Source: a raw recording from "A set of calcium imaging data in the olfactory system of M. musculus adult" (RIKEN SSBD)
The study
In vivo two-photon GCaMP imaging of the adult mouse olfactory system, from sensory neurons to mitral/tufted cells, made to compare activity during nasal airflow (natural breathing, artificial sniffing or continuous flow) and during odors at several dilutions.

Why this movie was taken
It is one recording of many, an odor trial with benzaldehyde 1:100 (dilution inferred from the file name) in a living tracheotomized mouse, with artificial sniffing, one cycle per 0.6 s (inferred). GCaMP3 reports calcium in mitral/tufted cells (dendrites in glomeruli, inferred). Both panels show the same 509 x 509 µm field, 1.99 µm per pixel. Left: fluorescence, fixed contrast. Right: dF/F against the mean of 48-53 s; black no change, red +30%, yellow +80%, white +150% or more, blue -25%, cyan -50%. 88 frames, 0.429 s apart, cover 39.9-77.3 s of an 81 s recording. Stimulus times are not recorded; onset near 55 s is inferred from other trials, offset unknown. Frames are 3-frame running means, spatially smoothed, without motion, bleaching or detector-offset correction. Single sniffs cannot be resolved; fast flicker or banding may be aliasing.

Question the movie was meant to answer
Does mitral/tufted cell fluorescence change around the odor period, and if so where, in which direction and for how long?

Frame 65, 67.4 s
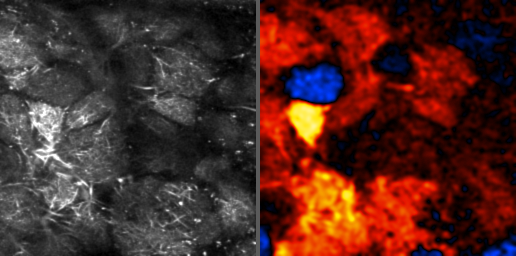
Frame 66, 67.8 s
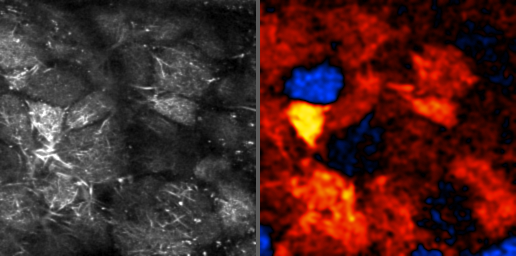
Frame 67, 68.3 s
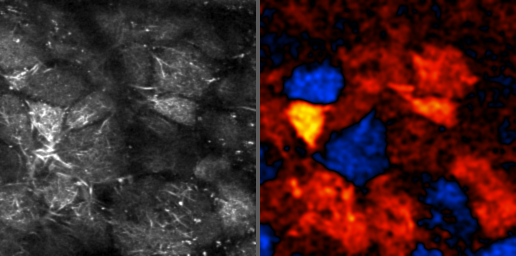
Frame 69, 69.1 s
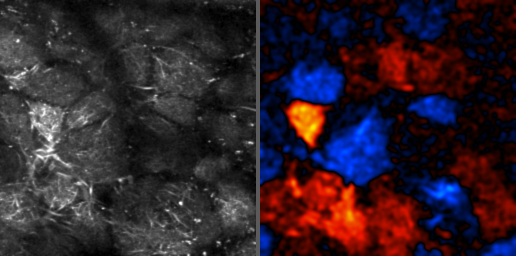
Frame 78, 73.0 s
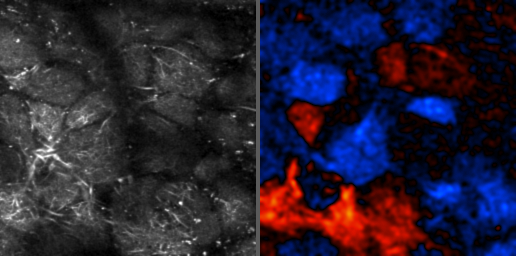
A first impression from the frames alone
On burst, loss of response, off burst, then undershoot in one glomerulus. Frames: the tufts reach about 100% at 56.2 s, fall to the surrounding level by 58.8 s and dip slightly below reference from about 61.4 s. They rise to about 40% at 67.8-68.3 s, then drop to about 17% below by 69.1 s and nearly 25% below by 73.0 s. The attached process brightens with the off burst. Notes report the same timing in repeat trials. Inference: the fast early decay while the wedge keeps climbing, plus the later burst, suggests excitation and inhibition of different speeds in one channel, with rebound when inhibition ends. Odor concentration sweeping through a receptor's inhibitory range is another possibility. At high dose the receptor or axon could be blocked, then pass back through its excitatory range as odor washes out.

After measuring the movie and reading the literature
Glomerulus fires at odor start and odor end
One spot of output-cell branches in a mouse's smell center lights up when an odor arrives, returns to its resting level while other spots still respond, flashes again for about a second as those others collapse, then stays dimmer than before; it does this in three of three trials of one mouse field, and similar on-and-off responses are already known.

The tests that would decide the cause, namely blank valve trials, other dilutions and durations, and sensory-axon imaging, were not available. What follows is a response pattern in one field of one animal, three trials.

The glomerulus right of centre responds in four phases in 3 of 3 trials. It rises to about +125% at 56.2 s, is back near reference by 61-62 s, jumps to about +50% at 68.3 s, and lies 22-29% below reference at 69.5-73 s. The off step is 4.9 to 13 times the largest same-form step before the odor. Images are stable to a fraction of a pixel, and subtracting the local surround strengthens burst and undershoot. The 3-frame averaging only blunts a burst; sniff aliasing before the odor reaches at most 9%.

The first reading needs correcting. An off step is not confined to one glomerulus: 7 of 16 regions that I chose by hand have one in all trials, three of them strongly. Six of 16 undershoot beyond 10%. Only this glomerulus, 1 of 16, has both. The bright upper process follows the glomerulus above rather than this one, and does not undershoot.

The burst begins at 67.4 s in each trial, as strongly driven glomeruli collapse. I infer odor offset; the record gives no valve times. The favoured account is that slower suppression or adaptation cancels excitation during the odor and that excitation briefly escapes at the end. Three of four regions below reference during the odor jump at offset. Several measurements go against it: the most suppressed region, at -28%, shows no burst in any trial; two others that had returned to reference show none in 5 of 6 trials; and this glomerulus is not clearly below reference before its burst. Suppression alone is therefore not sufficient. A falling concentration crossing an excitatory window remains nearly as good. Its simplest form predicts that the glomerulus with the latest off response starts first at onset; it starts later, but by about one frame and in one pair. A weak off step in tissue with no on response leaves room for an airflow change at the valve.

The source paper could not be read, so whether Figure S4A-B plots this is unknown. The nearest paper opened found both on and off responses in 28 of 500 mitral/tufted glomerular measurements and an off increase followed by suppression in 2 of 500, with complex dynamics not seen in input. Offset-locked and rebound responses are known in juxtaglomerular neurons. What remains is a very repeatable example of a known kind, joining on, off and undershoot in one glomerulus.

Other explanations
1. Falling concentration crossing an excitatory window (receptor inhibition, depolarisation block, or strong feed-forward inhibition at high dose), about 35%. For: the strong off glomeruli fire at both edges; glomerulus-specific failure to rebound is natural here. Against, weakly: the glomerulus with the latest, longest off response (135,62; half-rise 67.8-68.0 s) should be the most sensitive and start first, but starts at 55.7-55.9 s against 55.2-55.4 s for compact, after scan-row correction. This is one pair at about one frame, and its dimness delays threshold detection. The on decay of a few seconds needs concentration to keep rising slowly.
2. Airflow or pressure change at the valve, about 12%. For: weak off step over much of the right half, including far-right tissue with no on response and neuropil. Against: sharp borders and a slow sustained off in one glomerulus. Blank trials not available.
3. Motion, focus, bleaching, display, averaging, aliasing or neuropil artefact, about 3%: checks.

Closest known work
Nearest: PMC8474650 (opened): mouse M/T glomeruli, two-photon; 28/500 measurements with both on and off responses, 2/500 an off increase followed by suppression, 2/500 off only; the paper says complex dynamics were not seen in its input measurements. Same cell class and response form. Left as new: only the joining of on, off and undershoot in one glomerulus with benzaldehyde under artificial sniffing, and its near-identical repetition; the extended-data figure was not visible, so even that may be shown there.
PMC3578271 (opened): juxtaglomerular cells and glomerular regions with off responses (3% and 2%), tied to offset with three durations; rebound spiking in 4/7 inhibited cells. Mainly interneurons.
PMC8059884 (opened): glutamate input to M/T dendrites already carries transient and suppressive dynamics, so site may be upstream; no offset burst in passages read.
PMC3610170 (opened): apparent M/T offset responses from sniff bursts in awake mice; sniffing here is artificial (inferred).
PMC7335155 (opened): sensory-neuron antagonism; no offset match. PMC11908152, PMC4219419, PMC4672005, PMC12236928, PMC5719977 (opened): no matching offset burst in passages read.

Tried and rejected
Drift or focus jump; display scaling (both panels agree in form); neuropil contamination; partial-ROI effect (left and right halves agree, except that an independently active process contaminates the left half in trial 7, undershoot -12%); upper process as part of the compact glomerulus (rejected); uniqueness of the off step (rejected: 7 of 16 regions; off maps correlate 0.97-0.98 between trials); undershoot as a consequence of the off burst (rejected: 5 of 6 undershooting regions lack a 3/3 off step); suppression alone as sufficient for a burst (rejected by the -28% region). My earlier wording that off bursts occur only where the on response had decayed is narrowed: right border keeps a plateau of 15-20% of a 27% peak and still steps up. Frame-mean inversion used only for approximate duration.

